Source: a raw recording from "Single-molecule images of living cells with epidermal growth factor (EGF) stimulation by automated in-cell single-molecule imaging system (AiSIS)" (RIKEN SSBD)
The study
In the group's paper on this system, serum-starved CHO-K1 (Chinese hamster ovary) cells expressing human EGFR-GFP were found, focused and imaged automatically, and a robot added EGF or mock solution. The deposit holds one short movie per well from the inner 60 wells of a 96-well plate; 33 are available here.

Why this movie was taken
It is one well of that automated series, not chosen for any event. Its treatment (EGF dose or mock) and time since addition are unknown, and no addition is recorded during the movie. Single panel; grey is EGFR-GFP in the basal plasma membrane, by TIRF with 488 nm light (label and optics inferred). A spot may be one receptor, a cluster or unresolved neighbours. Field 37 µm across, 0.072 µm per pixel; 100 consecutive frames, 33 ms apart, 0 to 3.3 s. Scaled to 8 bits (brightest spots may be clipped; brightness not comparable between movies), lightly smoothed, fixed contrast, no time binning or photobleaching correction.

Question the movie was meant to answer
How are EGFR-GFP spots distributed on the basal membrane, and how do their positions and brightness behave over about 3 s?

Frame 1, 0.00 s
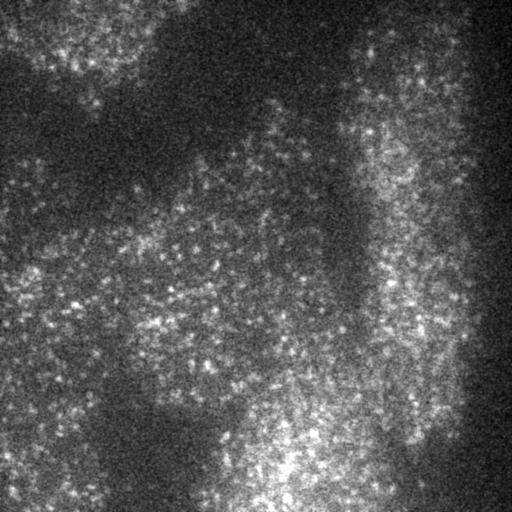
These CHO-K1 cells, which in other work make little or no EGFR of their own, carry human EGFR-GFP in the membrane pressed against the glass. EGFR is a single-pass receptor tyrosine kinase that diffuses in the membrane as monomers and some preformed dimers. EGF binding is known to favour dimers and larger clusters, in which the kinases phosphorylate each other's tails, recruit adaptors such as Grb2 and signal to Ras/ERK. Liganded receptors also slow down and enter endocytic sites, so mobility and spot brightness can report receptor state. The next 3 s can sample diffusion and trapping, but hardly the minutes-long course of internalisation.

At this moment receptors cover the basal membranes of several neighbouring cells, separated by dark, cell-free or poorly attached gaps. Expression or closeness to the glass differs between cells: the central cell shows mostly separable spots, while the one below it has such dense signal that receptors merge into a haze. Spot brightness varies within a cell, so the brighter ones probably hold several receptors or unresolved neighbours. A few spots line up in short rows in the central cell, perhaps along membrane folds or cortical actin. None of this reveals whether EGF is present, and one frame cannot separate mobile from trapped receptors.

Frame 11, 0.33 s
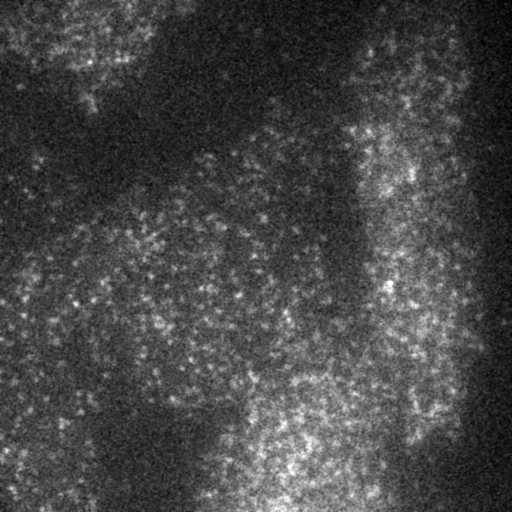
Receptors reshuffle within a third of a second while the cells hold their outlines, so lateral movement in the membrane, not cell movement, dominates here. Most spots in the central cell no longer match their earlier positions. A diffusion coefficient of about 0.2 µm²/s, typical of values reported for EGFR, would carry a receptor roughly 0.5 µm in this time, enough to confuse it with its neighbours.

A minority stay almost in place, including bright spots in the left-hand cell and in the tall right-hand cell; these receptors may be confined by cortical actin, clusters or coated pits. One bright spot low in the central cell weakens within about 0.1 s and is then lost, through bleaching, separation of overlapping receptors or movement away from the glass. The short rows noted earlier have largely broken up, so they were probably chance alignments rather than stable folds or actin tracks.

The dense lower cell dims modestly, more likely from GFP bleaching than internalisation, which takes minutes.

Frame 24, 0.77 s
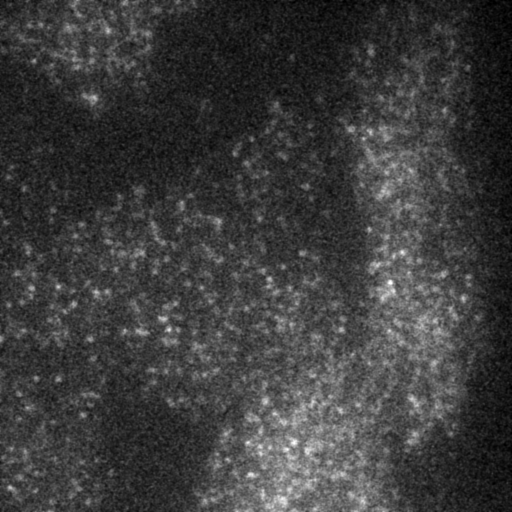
The receptors now separate more clearly into a mobile majority and a few places where receptor signal persists or builds up. Most spots in the central cell have again rearranged, as expected for continued diffusion. In its lower-left part, however, a bright group stays within about 1 µm for the whole interval, merging into a short streak near 0.53 s and then separating into two spots. Receptors there are probably mobile but locally confined, by cortical actin or a forming coated pit. The streak could also be two receptors passing within the resolution limit, so it does not prove dimerisation.

Signal persists in the bright patch midway down the tall right-hand cell. In the small protrusion of the upper-left cell it gathers instead, into a compact patch from about 0.5 s, gaining roughly half again relative to the general dimming. Receptors may be entering and pausing there, or the protrusion may have moved closer to the glass; neither requires one trapped complex.

The dense lower cell and the tall cell dim further with their outlines unchanged, which supports GFP bleaching over receptor removal.

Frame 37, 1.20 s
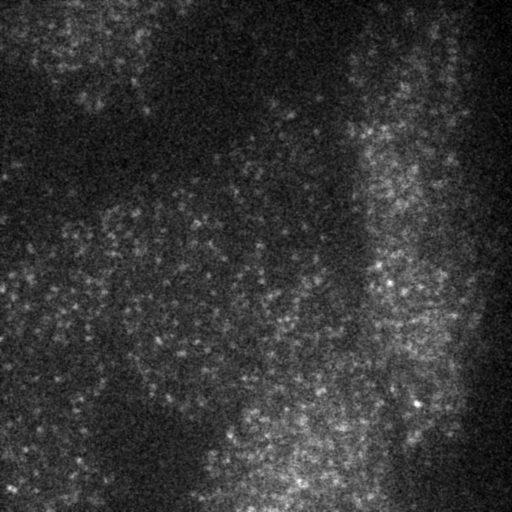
A few sites in the tall right-hand cell now hold receptors firmly, while the mobile majority keeps reshuffling around them. One bright spot midway down this cell stays in place throughout the 0.43 s, so it strengthens the case for a locally trapped receptor or cluster within that patch. Near the cell's lower end, a second spot brightens at an existing patch from about 0.9 s and then stays put. Receptors may have diffused into a clathrin-coated pit or an actin-bounded compartment there, though chance overlap or vesicle delivery could also explain the brightening. Such trapping also occurs without EGF, so it does not reveal the treatment.

Other sites prove temporary. The bright patch in the upper-left cell's protrusion fades into weaker, separate spots, and the group in the central cell's lower-left part largely disperses. Confinement at these two places therefore seems to last around a second or less, unless bleaching removed the brightest members. The dense lower cell keeps dimming without retracting, consistent with continued bleaching.

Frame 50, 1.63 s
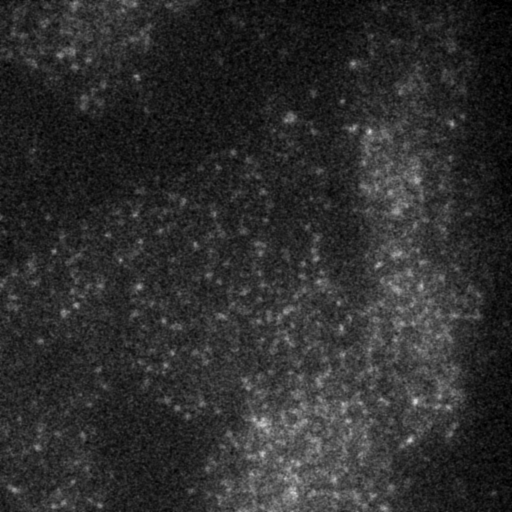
Receptor traps in the tall right-hand cell now show different lifetimes. The spot midway down this cell holds its place until about 1.53 s, then fades within about 0.1 s to a weak signal at the same place. Blinking or bleaching of one or a few GFPs, escape of the receptors or departure from the glass could each explain this; endocytosis is possible but not shown. The spot near the lower end persists with only slight jitter, somewhat dimmer, so those receptors remain confined.

At this cell's lower margin, receptor signal draws into a short streak along the edge by 1.40 s and largely keeps that orientation. Receptors there are probably held in, or moving along, a narrow membrane fold or edge protrusion, unlike the earlier rows that quickly broke up. At the central cell's upper tip, a faint spot at 1.20 s brightens to a maximum near 1.37 s and is weakening by 1.63 s. In the dense lower cell, a bright signal appears abruptly at 1.40 s and persists more weakly. Confinement sites therefore still gain receptors while most others reshuffle and bleaching continues.

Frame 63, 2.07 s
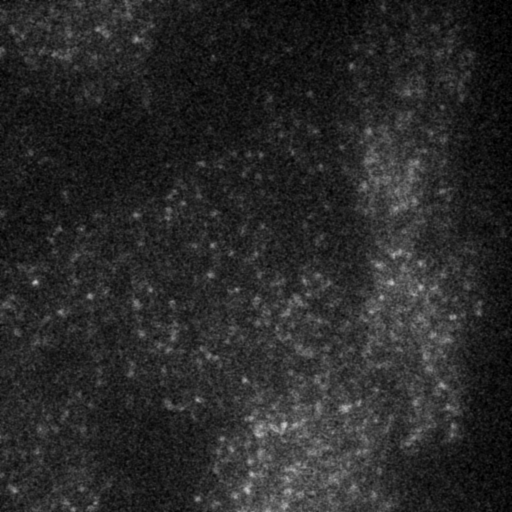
Confinement of receptors keeps turning over, and one trap regains its signal. Midway down the tall right-hand cell, the spot that had faded returns at 1.70 s within about 0.05 µm of its former position, roughly a quarter dimmer, and then stays fixed. So exact a return after about 0.1 s suggests the same immobile receptors with some GFPs blinking, or a small trap that refilled, rather than an unrelated new site.

The spot trapped near this cell's lower end holds its place and stays bright through 1.93 s, then falls to less than half by about 2.03 s, leaving a weak signal there. So abrupt a loss after about 1 s could be escape of most receptors from the trap, bleaching or departure from the glass; endocytosis is not shown.

At the upper margin of the dense lower cell, the lasting patch spreads into an uneven row about 3 µm long by 1.93 s. Receptors may be exchanging along a fold or close-contact strip, though chance overlap is possible in so dense a membrane. The central cell's tip signal fades soon after 1.63 s, so that confinement was brief. The tall cell's edge streak dims but keeps its orientation, favouring a membrane structure there.

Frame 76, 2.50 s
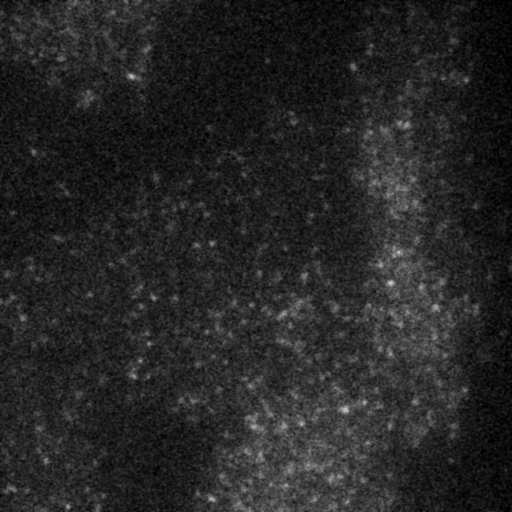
Receptor confinement continues to turn over, and two sites in the tall right-hand cell now stand out as long-lived. Midway down this cell, a receptor or small cluster stays fixed throughout, the one that returned at 1.70 s, and its site has held signal since the start apart from the dip near 1.63 s. At the cell's upper inner edge, another spot has also kept its place to within about 0.1 µm since the start. A companion about 2 µm from the midway spot, distinct since about 1.80 s, holds its place too but dims after 2.40 s. Coated pits or actin-bounded compartments could hold all three, with bleaching or escape dimming the companion.

Other sites lose definition. The tall cell's edge streak fades after about 2.13 s and is only a diffuse patch by 2.43 s, so that fold was either short-lived or emptied of fluorescent receptors. The dense cell's row breaks into separate spots, which weakens the case for a stable strip. Nearby, one spot there weakens and then recovers at the same place by 2.37 s, through GFP blinking, receptor exchange or chance overlap.

In the upper-left cell's protrusion, a compact receptor signal appears near 2.20 s and spreads into a hazy patch by 2.43 s, so this site gathers receptors a second time.

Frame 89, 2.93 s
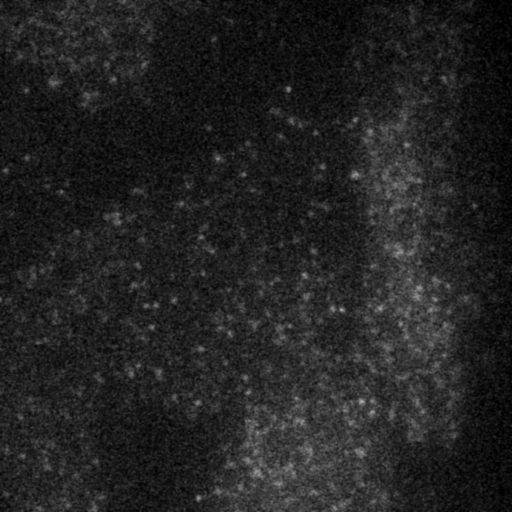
One of the longest-held receptor sites now empties, while others are revisited. Midway down the tall right-hand cell, the fixed spot falls from nearly full brightness at 2.53 s to background by 2.60 s and has not returned by 2.93 s, unlike its earlier brief dip. So abrupt a loss fits bleaching of the last one or few GFPs, escape or departure from the glass; endocytosis is not shown. About 2.4 µm farther up the cell, receptor signal persists at another site, though it flickers, and the companion spot also stays in place.

At the central cell's upper tip, where signal faded after 1.63 s, receptors form a short row by about 2.80 s that is still present at 2.93 s, probably marking a thin edge or fold. In the upper-left cell's protrusion, receptor signal alternates between compact and hazy but keeps its place, so part of the confinement seems tied to the site rather than to one complex. Near the tall cell's lower margin, a curved streak lasts only from about 2.77 to 2.83 s, about 1 µm inside the former edge streak and differently oriented, so chance alignment is likelier than the same fold refilling.

In the dense cell, one spot brightens at 2.60 s but is lost within about 0.2 s, through overlap, blinking or movement. Beside the tall cell, two spots about 0.7 µm apart emerge from an elongated signal, more likely neighbours than a splitting dimer.

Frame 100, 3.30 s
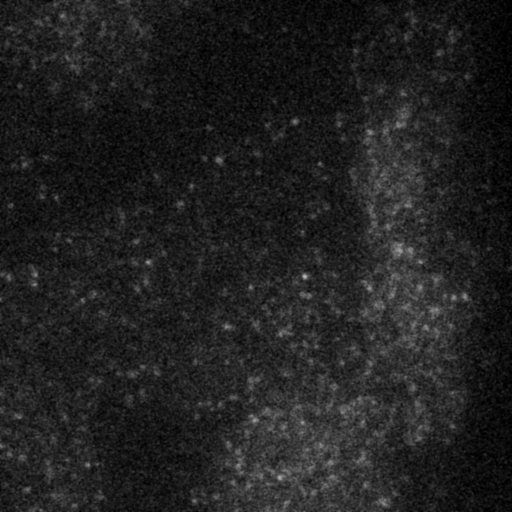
Some receptors in the central cell are now clearly confined: one spot in its interior, toward the tall cell, stays within about 0.2 µm throughout while its neighbours reshuffle, then nearly doubles in brightness at 3.27 to 3.30 s, perhaps as another receptor joins or passes within the resolution limit. A second spot on the cell's upper-left margin also holds its place, though it weakens near 3.20 s, and other spots intermittently line that border, probably along a membrane edge or fold. Receptors at the tip thin from a row to mainly one spot.

Midway down the tall cell, receptor signal persists at one site. At the dense cell's upper margin, a spot weakens near 3.07 s, returns by 3.13 s and blurs by 3.30 s, fitting revisiting, blinking or chance overlap. Of the two spots beside the tall cell, the nearer one has faded by 3.00 s while the other holds until about 3.23 s, so they behave independently. The upper-left protrusion nearly empties by about 3.10 s.

Across 3.3 s, mostly mobile receptors coexist with confinement sites that last from tenths of a second to, in a few cases, the whole movie, while dimming probably reflects bleaching. This alone cannot identify the well as EGF or mock.

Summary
Human EGFR-GFP diffuses in the basal membranes of several neighbouring CHO-K1 cells, which differ in receptor density or closeness to the glass. From 0 to 3.3 s the cells keep their outlines while most receptors reshuffle; by 0.33 s only about one in six central-cell spots still matches its earlier position. A minority are confined, for tenths of a second up to the whole movie. In the tall cell, the site midway down holds signal from 0.00 to 2.57 s with one dip of about 0.1 s near 1.63 s, then loses it within two frames. A spot near the lower end holds from about 0.9 to 1.93 s and falls to a weak remnant, and one at the upper inner edge stays for all 3.3 s. Other sites fill, empty and refill, including the central cell's tip (from 1.20 s, again by 2.80 s) and the upper-left cell's protrusion (from 0.5 s, again from 2.20 s). Actin corrals, coated pits or membrane folds could hold these receptors, but none is labelled. All cells dim steadily, most likely by GFP bleaching or long dark states, because known internalisation takes minutes. Neither dimerisation, signalling nor endocytosis was shown.

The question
Partly answered. Receptors are spread across each basal membrane as spots of unequal brightness, separable in the central cell but merged in the dense one (0.00 s). Most are mobile, since few positions match between 0.00 and 0.33 s. About 10% of spots in the central cell and 18% in the tall cell lie at sites that hold signal for most of the surrounding second. In other cells, EGFR switches reversibly among free, confined and immobile states lasting about 0.5 to 1 s, and the immobile state does not require ligand (PMC4648588), so such pauses do not reveal EGF. Individual spots brighten, flicker or disappear within about 0.1 s, while overall brightness falls through 3.30 s. Density, overlap and bleaching prevent reliable counts of diffusion states or receptors per spot. EGF or mock cannot be assigned without matched wells.

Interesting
1. Some receptor sites outlast a second. About 55 sites across the cells hold a spot in at least 40 of the 100 frames, whereas randomly displaced spots never share a place in more than 15. They switch on and off separately, so a fixed camera pattern is unlikely. Midway down the tall cell, signal returned to within about 0.05 µm after its dip, which fits GFP blinking in an immobile cluster or refilling of a trap such as a coated pit. Confidence is high for persistence, low for cause. Test: recordings with brighter, more stable labels, plus labelled clathrin and actin.

2. Signal persists or recurs at cell margins: the tall cell's upper inner edge (0.00 to 3.30 s), the central cell's tip and the upper-left protrusion. Folds or adhesion-linked membrane could hold receptors or simply add membrane near the glass. Confidence is moderate. Test: a membrane dye or untargeted membrane GFP, plus labelled paxillin.

3. The cells lose different shares of their signal. After subtraction of nearby cell-free signal, the middle of the tall cell keeps about 46%, the dense cell 35% and the central and left cells under 30%, so loss does not simply follow receptor density. Uneven illumination is the simplest explanation; different receptor resupply from outside the illuminated membrane is possible. Confidence is low. Test: an illumination map and FRAP.

